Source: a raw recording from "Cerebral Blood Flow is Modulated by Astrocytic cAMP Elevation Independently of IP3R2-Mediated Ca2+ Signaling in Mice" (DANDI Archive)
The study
The authors ask whether a rise in cAMP in astrocytes, the cells that wrap brain blood vessels, changes vessel diameter, and whether this needs calcium release through the IP3 receptor IP3R2. Mouse cortical astrocytes express bPAC, a bacterial enzyme that makes cAMP under blue light.

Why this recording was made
It is one of many, in IP3R2 wild-type and knockout mice; nobody chose it for what it shows, so it may be uneventful. Here: awake wild-type female, 15 weeks, somatosensory cortex from above, one-photon macroscope. Albumin-mScarlet labels plasma, so surface vessels are bright; astrocytes, cAMP and calcium are not shown. Left: fluorescence. Right: change from the first 14 s, -5% (black) to +5% (white), mid-grey none. Bright lines along both walls mean widening, dark lines narrowing; one bright and one dark wall means movement. Blue light: 14.2 to 15.2 s; dimming of all vessels then is camera leak. The clip is an excerpt, 0 to 89.4 s, 150 frames about 0.6 s apart, each averaging 3 raw frames. Small sideways shifts were corrected and broad brightness changes divided out; slow even brightening can be background bleaching. Scale not recorded.

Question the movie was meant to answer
Does the diameter of surface vessels change after the blue-light pulse, and if so which vessels, in which direction, and when?

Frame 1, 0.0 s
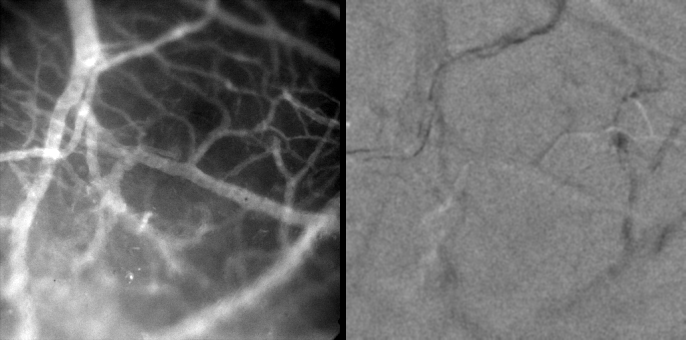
The system is the surface circulation of awake mouse somatosensory cortex, with plasma labelled by albumin-mScarlet. Pial arteries, ringed by contractile smooth muscle, spread blood over the cortex and feed arterioles that dive into it, while thin-walled veins collect the return and change calibre far less actively. The broad trunk along one side looks like a vein, and so does the straight vessel that gathers fine tributaries and ends at the wide vessel on the opposite side. The slimmer vessel that comes in from the top edge, meets the broad trunk, follows it and leaves sideways is probably an artery. The wide vessel may hold both, a vein with an artery lying along it. Astrocyte endfeet wrap vessels mainly inside the tissue and line the brain surface beneath the pial ones. The light pulse at 14.2 s will make bPAC raise cAMP in these unseen cells, testing whether that alters vessel tone when IP3R2 is intact.

No stimulus has yet been given, but the arterial tone is not fixed. The presumed artery has dark lines along both walls for much of its course and is about 3 to 4% narrower than its average over the first 14 s, probably through spontaneous vasomotion or a change in arousal. A small forked vessel, which crosses the collecting vein to reach the wide vessel, is dark along its length as well. It is too thin and blurred to show two walls here, so it has probably narrowed with the artery and may be an arterial branch. Fine tributaries nearby brighten or darken separately, as expected if their plasma and red-cell content varies.

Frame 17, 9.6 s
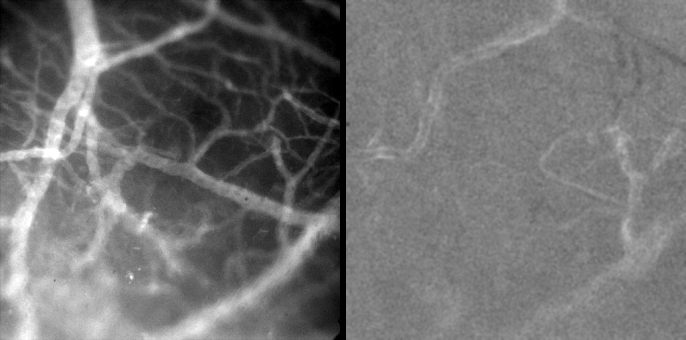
The presumed artery keeps changing calibre without any stimulus, so its narrowing at 0 s was one phase of a fluctuation. Both walls repeatedly alternate between dark and bright within a few seconds, from about 5 to 7% narrower than average at 6.6 s to 3 to 4% wider now. Smooth muscle vasomotion or shifts in arousal could drive this. Heartbeat and breathing are less likely, because each frame averages about 0.6 s and the calibre changes smoothly over several frames. There is no net trend.

The small forked vessel now brightens along its whole length, reversing its earlier darkening, and the brightness runs on into the wide vessel. Since this comes with the artery's widening, as the darkening came with its narrowing, the fork is probably an arterial branch dilating with it. A curved tributary behaves differently: it sends a bright streak along one edge of the vein it joins, and the same route carried a dark streak at 1.8 s. This fits unmixed laminar streams of varying plasma and red-cell content better than wall movement. Any response to light must exceed or outlast these swings.

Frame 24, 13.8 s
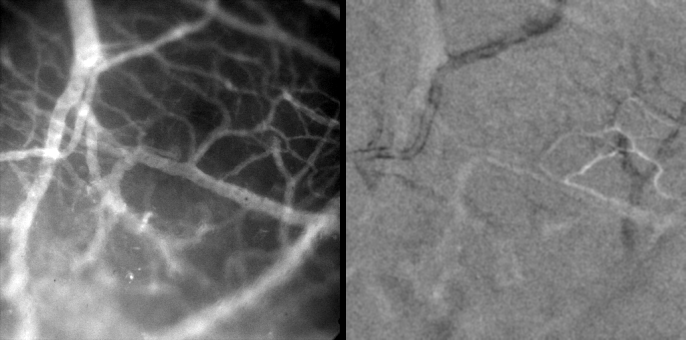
The system enters the light pulse with its arterial tone still swinging. The presumed artery widens by about 4 to 5%, with bright lines along both walls at 12.0 to 12.6 s, returns near its average at 13.2 s, and at 13.8 s is clearly narrowed along most of its visible course, by about 5 to 7%, both walls dark. It is the strongest narrowing in this interval. bPAC cannot explain it: the light is not due until 14.2 s and the vessels show no uniform dimming. Smooth muscle vasomotion or an arousal shift remain the likely causes.

The forked vessel narrows with it, darkening across its lumen at 13.8 s, which again suggests that it is arterial. The small veins change independently: at 13.8 s two fine branches brighten along their length, and one feeds a bright streak that runs along the vein it joins toward the wide vessel, which fits a plasma-rich stream better than a shared diameter change. Since the artery starts the pulse narrowed, simple recovery could later mimic the start of a light-evoked dilation.

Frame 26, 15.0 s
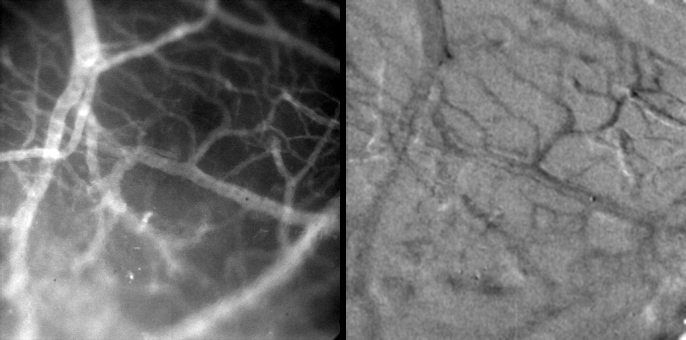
The blue light is now on, so bPAC in the astrocytes should be starting to make cAMP, but the vessels show no response that can be credited to it. From 14.4 s the trunk, the collecting vein and many fine branches darken across their lumens. Such widespread dimming is expected from camera leak and is not evidence of constriction. Some fine veins darken more than others, which may add their usual variation in plasma content, while paired bright and dark edges on nearby fine branches suggest slight movement or a focus change.

The presumed artery is still about 6% narrow at 14.4 s, continuing the narrowing that began before the pulse, and the forked vessel is narrow too. By 15.0 s the artery is back near its average calibre, its sideways-leaving segment is faintly bright, and the fork's limbs begin to brighten along one side. This reversal matches the speed of the earlier swings and comes less than a second after light onset, so spontaneous recovery is likelier than astrocyte signalling reaching smooth muscle. Calibre after the light ends will be more informative.

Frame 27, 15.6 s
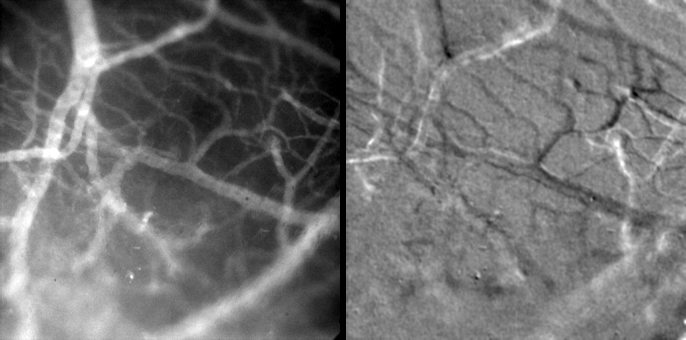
The presumed artery has gone from near its average calibre to clearly wider, by about 8 to 10%. Bright lines now flank the segment entering from the top edge, continue beside the trunk and reach the sideways-leaving branch. Its smooth muscle is probably relaxing along the whole path. This comes about 1.4 s after light onset and is already about twice the size of any widening before the light, which never passed about 5%. It may still start as recovery from the narrowing at 13.8 to 14.4 s, but recovery alone would not overshoot this far. A bPAC effect, arousal by the flash, or a larger spontaneous swing could all produce it. Blue light itself can also relax arteriolar smooth muscle in mice without any light-sensitive protein if the dose is high enough (PMC5290324), and the dose here is not given.

The forked vessel widens with it, most clearly in its finer limb, and the brightness continues past the darker vein it crosses and into the wide vessel. Because limbs, stem and artery rise together, this is probably dilation of another arterial branch. The crossed vein and its curved tributary stay dark after the pulse should have ended, so leak alone cannot explain their darkening; red-cell-rich blood or a focus shift probably contributes.

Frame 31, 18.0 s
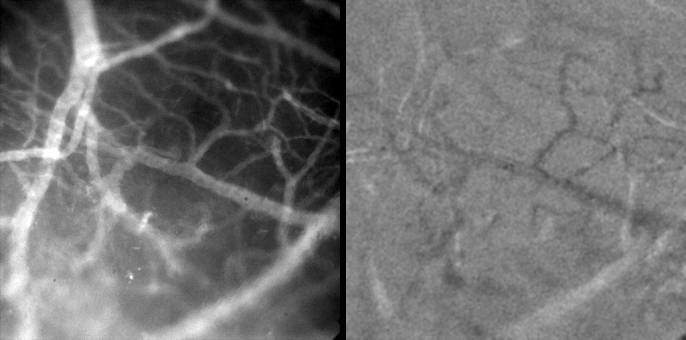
The presumed artery holds its wider calibre for about 2 s and then gives it up. It peaks at 16.8 s, about 11% wider on the entering segment and 13% on the sideways branch, weakens at 17.4 s and is only 1 to 4% wide at 18.0 s, nearly 3 s after the light ended. This is two to three times the largest widening before the light and lasts longer, so it stands out from the earlier swings, but it is brief. Arousal by the flash, a direct effect of light on smooth muscle, or fast bPAC signalling could each cause it, and a chance large swing is not excluded.

Many bright and dark edges on unrelated fine branches fade together at 18.0 s, so a brief brain movement or focus shift probably exaggerated the pattern, perhaps including some of the arterial widening.

The forked vessel dilates and recovers with the artery, both limbs and the stem reaching 7 to 10% at about 16.8 s. The wide vessel brightens along the same course, peaks slightly later at 17.4 s and then fades, as an artery running along it would. The crossed vein and curved tributary remain darker, supporting red-cell-rich flow there.

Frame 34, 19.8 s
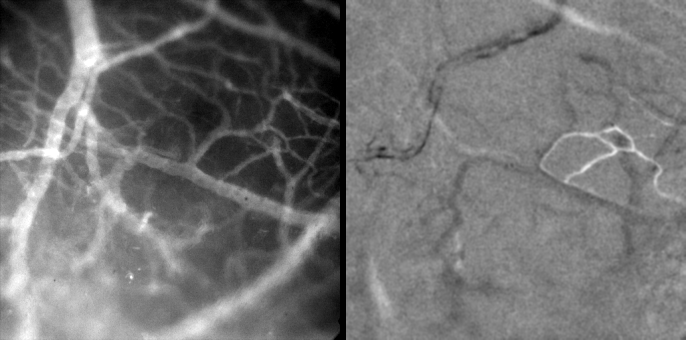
The presumed artery now narrows along its whole visible course. Dark lines appear along its entering segment at 18.6 s and are stronger by 19.2 to 19.8 s beside the trunk and on the sideways branch, where the calibre is 6 to 8% below average. Its smooth muscle is probably contracting, about 4 to 5 s after the pulse. Since similar narrowing came before the light at 13.8 s, vasomotion, arousal or a rebound from the dilation all remain possible; duration will be the better test.

A plasma-rich bolus, probably poor in red cells, crosses a fine venous network. It lights a small loop, spreads into the branches by 19.2 s and by 19.8 s fills the curved tributary, leaving a bright streak along the near edge of the vein it joins. This sharp front and side-hugging stream repeat the 9.6 s pattern, supporting laminar flow over dilation. The forked vessel, in contrast, loses its brightness along its whole length and turns slightly dark, and the wide vessel fades with it. They narrow with the artery, with no front passing through.

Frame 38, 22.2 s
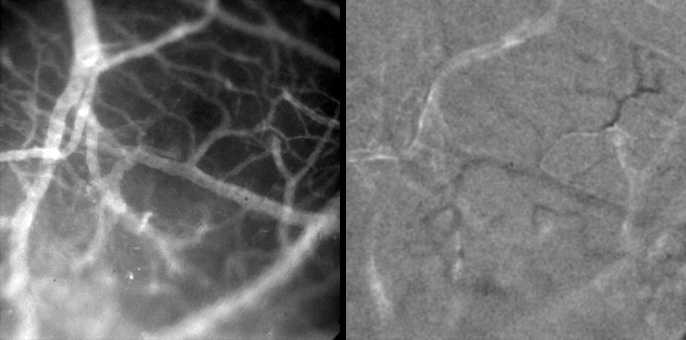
The presumed artery reverses again: its smooth muscle probably relaxes, ending a contraction that lasted only 2 to 3 s. Both walls are still dark at 20.4 s, weaken at 21.0 s, and give way at 21.6 to 22.2 s to brightness along the entering segment, the course beside the trunk and the sideways branch, now 4 to 7% wider than average. Seven seconds after the light, the artery has therefore swung both below and above its baseline, as it did before the pulse, which favours vasomotion or arousal over a sustained bPAC effect so far.

The plasma-rich bolus drains from the fine network. Its side-hugging streak runs on toward the wide vessel by 20.4 to 21.0 s, then loop, branches and streak fade together. A fine branch meeting the loop darkens from 21.0 s, probably with red-cell-rich blood, though narrowing cannot be excluded in so thin a vessel. Its dark stretch stops at the junction without visibly advancing. The forked vessel brightens by 22.2 s and is about 3% wider, dilating with the artery rather than filling with a different kind of blood.

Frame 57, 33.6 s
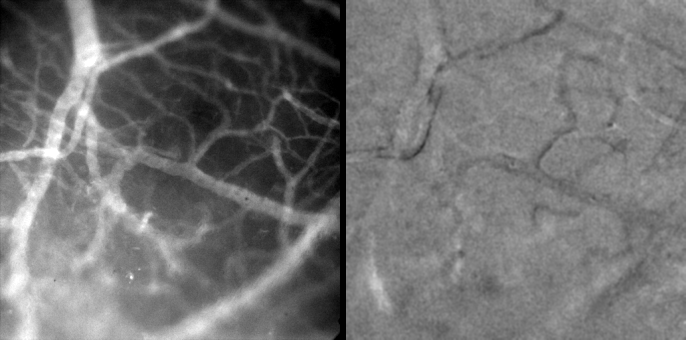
The presumed artery swings again, but the swings now lie higher than before the light. At 24.0 s, almost 9 s after the light ended, paired bright lines run along its entering segment, its course beside the trunk and its sideways branch, and the widening of 10 to 12% about equals the peak at 16.8 s. The artery dips to near its average or just below at 25.2 s, is 4 to 8% wider for most of 27.0 to 30.0 s, dips at 30.6 to 31.2 s, widens by 7 to 8% at 32.4 s and by 33.6 s is dark along both walls for much of its course. These dips reach only 2 to 3% below average, against 5 to 7% before the light and 6 to 8% at 19.8 s. The smooth muscle therefore spends more of this interval relaxed than contracted. That could be a slow, weak bPAC effect, but higher arousal or a slow spontaneous change would look the same.

The forked vessel and the wide vessel brighten with the artery at 24.0 s and then weaken, again as arterial branches would. The crossed vein stays dark, at times along both edges, so slight narrowing now joins low plasma content as a possibility there.

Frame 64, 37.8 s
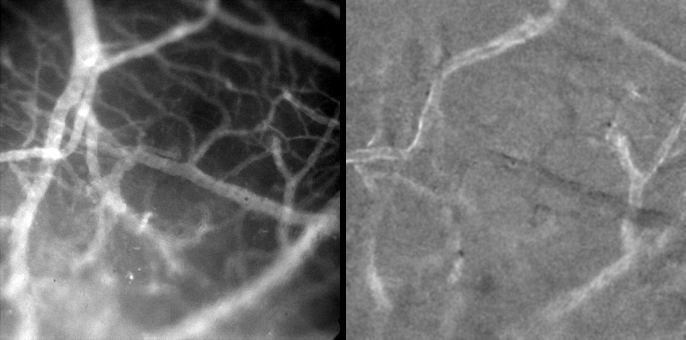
The presumed artery's smooth muscle probably relaxes twice here. The narrowing at 33.6 s gives way, after mixed wall signals that suggest movement at 34.2 s, to a widening of 3 to 6% at 34.8 to 35.4 s. The artery is back near its average at 36.0 s, then 6 to 7% wider by 37.8 s, with bright walls along its entering segment, beside the trunk and on the sideways branch. This second widening comes more than 22 s after the light. Its size could fit a delayed bPAC effect, but it must persist to stand apart from vasomotion or arousal.

The forked vessel widens, recovers and widens again in step with the artery, to about 8% at 37.8 s. At 36.6 s one limb is about 5% wide while the stem is 2% and the artery near its average, so the dilation may begin in the finer branch and reach the larger vessel about one frame later, as conducted relaxation would. The crossed vein darkens beside the crossing as the fork widens, perhaps through slight compression or red-cell-rich flow.

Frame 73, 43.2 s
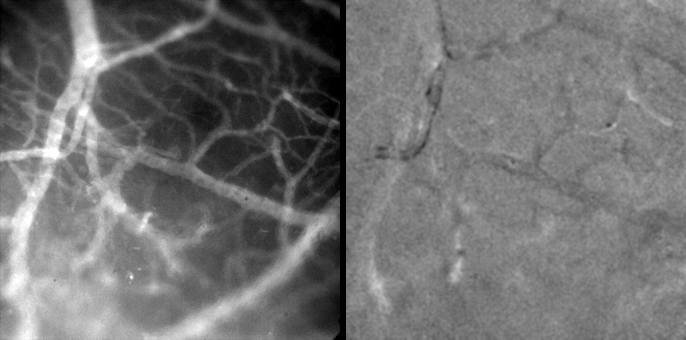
The presumed artery stays relaxed for several seconds, then its smooth muscle probably contracts again. Both walls are bright along most of its course at 38.4 s, when it is about 9% wider, and remain so at 6 to 7% through 40.8 s. They fade at 41.4 s, recover slightly at 42.0 s, and by 43.2 s the segment beside the trunk and the sideways branch are clearly dark-walled, the entering segment less so. This widening is not held: 28 s after the light, the artery is 2 to 4% below its pre-light average. But that dip is shallower than the ones before the light, so the tone swings around a slightly more relaxed level, which vasomotion, raised arousal or a weak bPAC effect could explain.

The forked vessel and the wide vessel peak together at 38.4 s, weaken at 39.6 s, partly recover by 40.8 s and fade by 41.4 s, sharing the arterial rhythm. At 43.2 s the fork is at or just above its average while the artery is narrow, so the branches do not recover tone equally. The crossed vein stays dark along its length even after they fade, so compression alone cannot explain it. At 43.2 s a fine network branch brightens separately, probably with plasma-rich flow.

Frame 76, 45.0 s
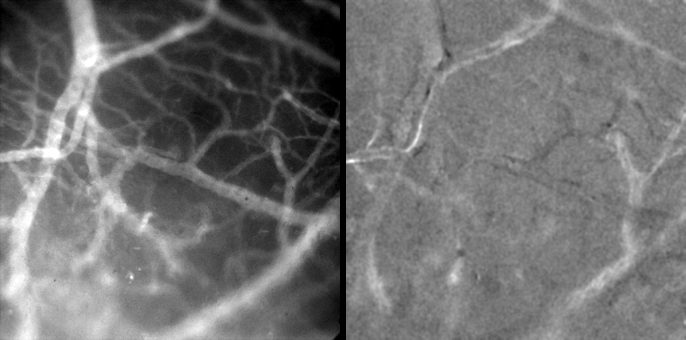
The presumed artery reverses within about 1 s, as its smooth muscle probably relaxes. The wall beside the trunk and the sideways branch are still dark at 43.8 s, turn bright by 44.4 s, and are stronger at 45.0 s. By then both walls of the entering segment and the sideways branch are bright and the artery is 5 to 6% wider than average. The trunk's own nearby edge stays dark and the adjoining artery walls are uneven, so slight movement may add to the signal there. Thirty seconds after the light, the artery is still swinging, so any bPAC effect would have to be a shift under the swings rather than a held dilation.

The forked vessel and wide vessel brighten with the artery, both limbs and the stem rising together at 44.4 s. No front is resolved, as expected for synchronous arterial dilation. The wide vessel is brightest along one strip rather than across its full width, which fits an artery lying along a vein.

The curved tributary turns from bright to dark, probably as red-cell-rich blood replaces plasma-rich flow, and the crossed vein it joins stays dark.

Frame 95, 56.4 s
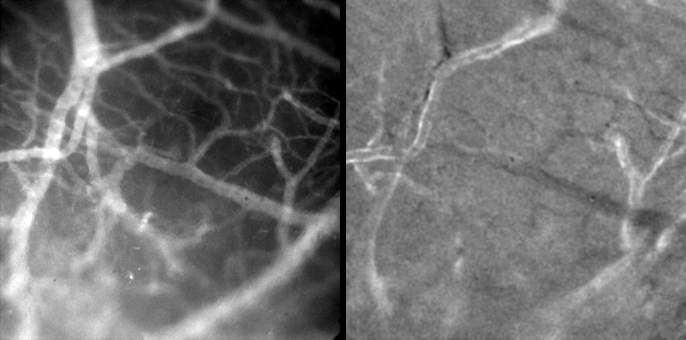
The presumed artery goes through two more swings, its smooth muscle probably relaxing and recovering tone each time, around a higher average calibre than before the light. It is 10 to 12% wider at 47.4 s and both walls of the entering segment stay bright through 48.6 s, while the sideways branch weakens. By 50.4 s it is near its average, at 51.6 to 52.2 s it is 7 to 8% wider again, at 52.8 to 53.4 s it returns to average, and it then widens at 54.6 s and more strongly, by 9 to 11%, at 56.4 s. The troughs reach baseline without clear narrowing. An upward drift in mean calibre therefore looks likely, 41 s after the light. Slow bPAC action, sustained arousal or a slow spontaneous change could produce it, while vasomotion explains the swings on top.

The forked vessel weakens and returns with the artery, with paired bright edges on its finer limb by 56.4 s, as in a dilating artery. The wide vessel brightens on both sides of the junction. The crossed vein darkens most around the crossing at 56.4 s, perhaps through compression, but it was also dark at 50.4 and 52.8 s, so red-cell-rich flow probably contributes.

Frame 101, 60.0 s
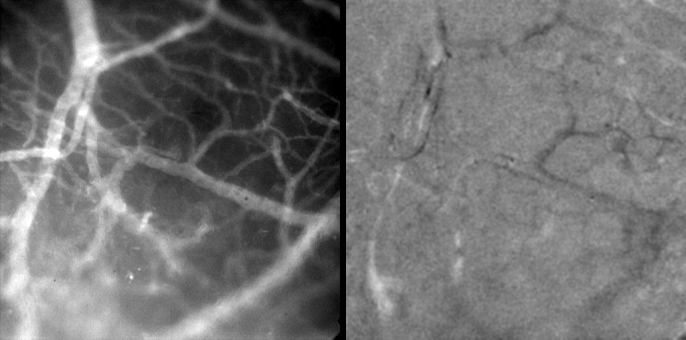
The presumed artery finishes its dilation and its smooth muscle probably regains tone. Both walls are brightest at 57.0 s, when the artery is 12 to 14% wider than average, are still bright at 57.6 s, and mostly lose that signal by 58.2 s. By 60.0 s the entering segment and parts of the course beside the trunk are modestly dark-walled, but the calibre is only 2% below average at most. The peak is more than twice the highest before the light, and the trough is shallower than the earlier ones, so the upward shift in mean calibre persists about 45 s after the light under continuing swings. Fine bright edges appear briefly at 58.2 s, so movement may sharpen the apparent drop.

The forked vessel peaks and fades with the artery, as expected for a shared arterial swing. The crossed vein's dark patch lightens in step, supporting compression there. From 58.8 s, however, the curved tributary darkens and, by 60.0 s, a dark streak follows the near edge of the vein it joins, probably red-cell-rich flow. Darkening then appears beside the wide vessel, as if the stream drains there, so a vein probably runs with the artery along that course.

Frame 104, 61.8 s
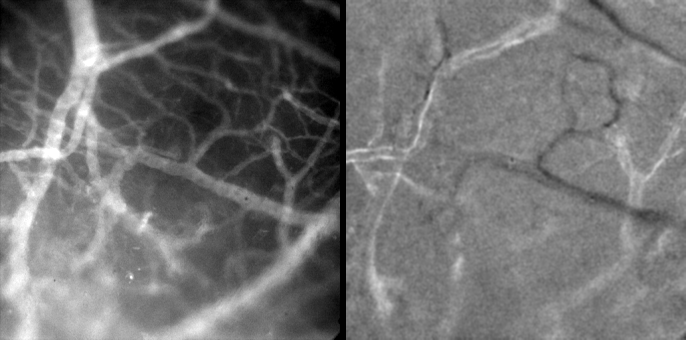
The presumed artery dilates again, its smooth muscle probably relaxing within about 2 s of the narrowing at 60.0 s. The entering segment and sideways branch begin to brighten at 60.6 s. By 61.8 s both have clear paired bright walls, 7 to 10% wider than average, and the course beside the trunk is bright too. Starting about 45 s after the light, this repeats the earlier swings, so the single rise looks like vasomotion or arousal, whatever sets the raised average beneath it.

The forked vessel widens with it. Its stem has two bright walls by 61.8 s, and brightness resumes beyond the crossed vein in the wide vessel, where the arterial part of that course probably lies. The same place was dark when the artery was narrow.

The curved tributary and crossed vein already darken at 60.6 s, before the fork clearly widens, so red-cell-rich flow probably contributes; the darkest patch, beside the crossing, could add compression. A vein-like vessel near the entering artery also darkens from 61.2 s, through either cause.

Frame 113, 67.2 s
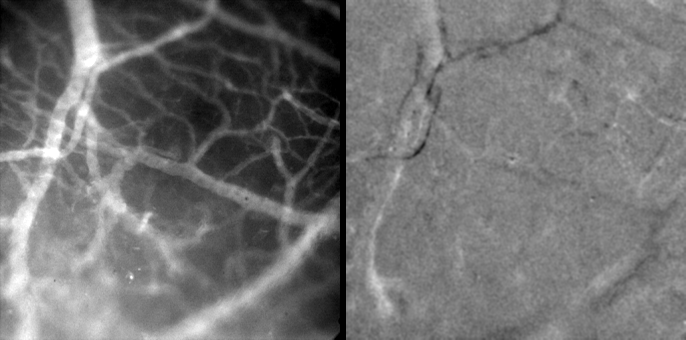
The presumed artery keeps most of its dilation for about 5 s and then loses it abruptly, as its smooth muscle probably contracts. Paired bright walls persist along the entering segment and sideways branch through 66.0 s, strongest at 64.2 s, when the artery is 9 to 10% wider, and weaker at 62.4 and 65.4 s. By 67.2 s the entering segment and the course beside the trunk are dark-walled, and the artery is 3 to 4% below average. This reversal within 1.2 s, about 52 s after the light ended, shows that smooth muscle can still contract freely, so no held dilation is present. The trough remains shallower than those before the light. The trunk's far edge also darkens while its lumen stays bright, so a focus shift or slight movement may exaggerate the narrowing.

The forked vessel stays wide with the artery and returns only to its average at 67.2 s, a shared arterial swing around a raised level. The wide vessel then has bright and dark stripes side by side, which fits an artery and a vein sharing its course. The curved tributary fades by 62.4 s and darkens again by 66.0 s while the fork stays wide, so red-cell-rich flow explains it better than compression. The trunk's lower edge stays bright throughout, independent of arterial tone.

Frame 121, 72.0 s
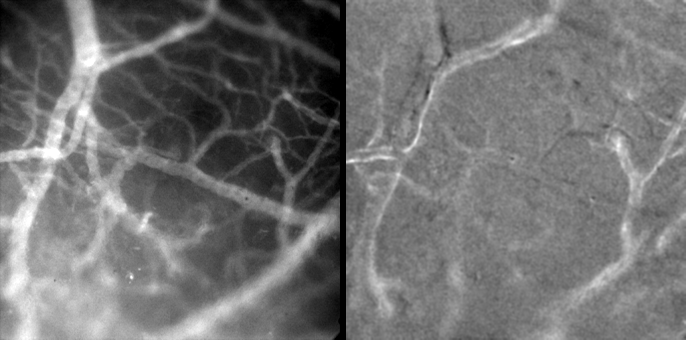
The presumed artery goes through nearly two swings in 5 s. Its narrowing at 67.2 s is already reversing at 67.8 s, first in the sideways branch and the fork. By 69.0 s the artery is 8 to 9% wide, by 70.2 s it is near its average, with some dark walls beside the trunk, and by 72.0 s it is 8 to 12% wide again, with paired bright walls on the entering segment and sideways branch. Each rise builds over two or three frames, and every frame already averages about 0.6 s, so fast smooth muscle relaxation and contraction explain the swings better than aliased heartbeat or breathing. In naturally sleeping mice, pial arteries show strong oscillations at 0.1 to 0.3 Hz and 0.3 to 1 Hz, matched in wakefulness only during locomotion (PMC9941497), so movement or state could drive them here. Nothing in this interval points to bPAC as the cause of an individual swing.

The forked vessel rises and fades with the artery, and the wide vessel broadly follows, supporting shared arterial pressure or tone. The crossed vein stays only faintly darkened while the fork is wide, so compression, if it occurs, is not the only control there. The curved tributary is dark at both 70.2 and 72.0 s, whatever the fork's calibre, probably through red-cell-rich flow.

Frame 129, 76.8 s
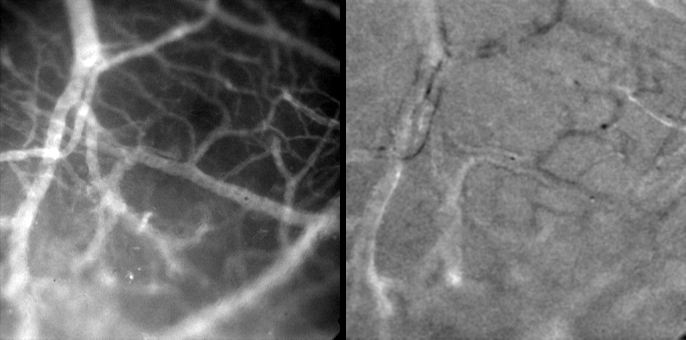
The presumed artery dilates further than at any earlier time and then loses the dilation, probably by smooth muscle contraction. It stays 8 to 13% wide from 72.6 s and reaches 12 to 16% at 74.4 to 75.6 s, three times the highest calibre change before the light. Paired bright walls on the entering segment and sideways branch weaken by 76.2 s, and at 76.8 s the entering segment is patchily dark and the course beside the trunk clearly dark-walled, about 1 to 4% below average. About 61 s after the light ended, the artery thus still swings through its baseline while its peaks have grown. That opposes a held dilation but not a slow rise in mean calibre. The forked vessel, after a dip at 73.8 s, recovers with its fine side branches, to 9 to 13% wider, and then fades with the artery.

Red-cell-rich blood probably drains through the curved tributary into the crossed vein. Darkness extends around its bend at 72.6 s and by 73.8 s follows the vein's near edge past the fork; the pathway clears by 75.0 s, then darkens again. Because the vein is dark there while the fork is weaker, red-cell-rich flow must contribute, whatever compression adds. By 76.8 s a converging branch on the opposite side fills with brightness, probably plasma-rich, that continues into the same vein.

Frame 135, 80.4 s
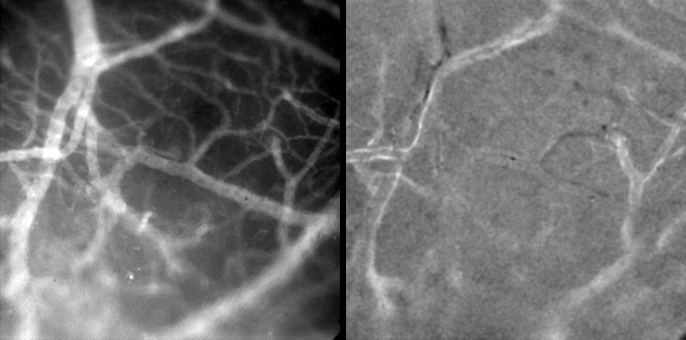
The presumed artery dilates progressively over about 3 s, probably as its smooth muscle relaxes. Its entering segment is still 5% narrow at 77.4 s, when the sideways branch is already back at its average. At 78.0 s the sideways branch is 5% wide and parts of the fork are 4 to 6% wide, while the entering segment is only at its average; it follows at 79.2 s, and all are strongest, at 8 to 10%, by 80.4 s. The sideways branch and fork also led at 67.8 s. The relaxation may therefore be conducted along the wall from smaller branches to the larger vessel, as pial arteries do after sensory stimulation in awake mice (PMC7481125), though flow direction is unproven here and the lead is about one frame. About 65 s after the light, bPAC is still an unlikely trigger for a single new swing.

The forked vessel brightens from 78.0 s and the wide vessel follows, supporting shared arterial dilation.

The opposite converging branch loses its plasma-rich signal by 78.0 s. Red-cell-rich blood probably then drains through the curved tributary, darkening the crossed vein downstream at 79.2 s. That vein clears as the fork peaks, so compression did not dominate this time.

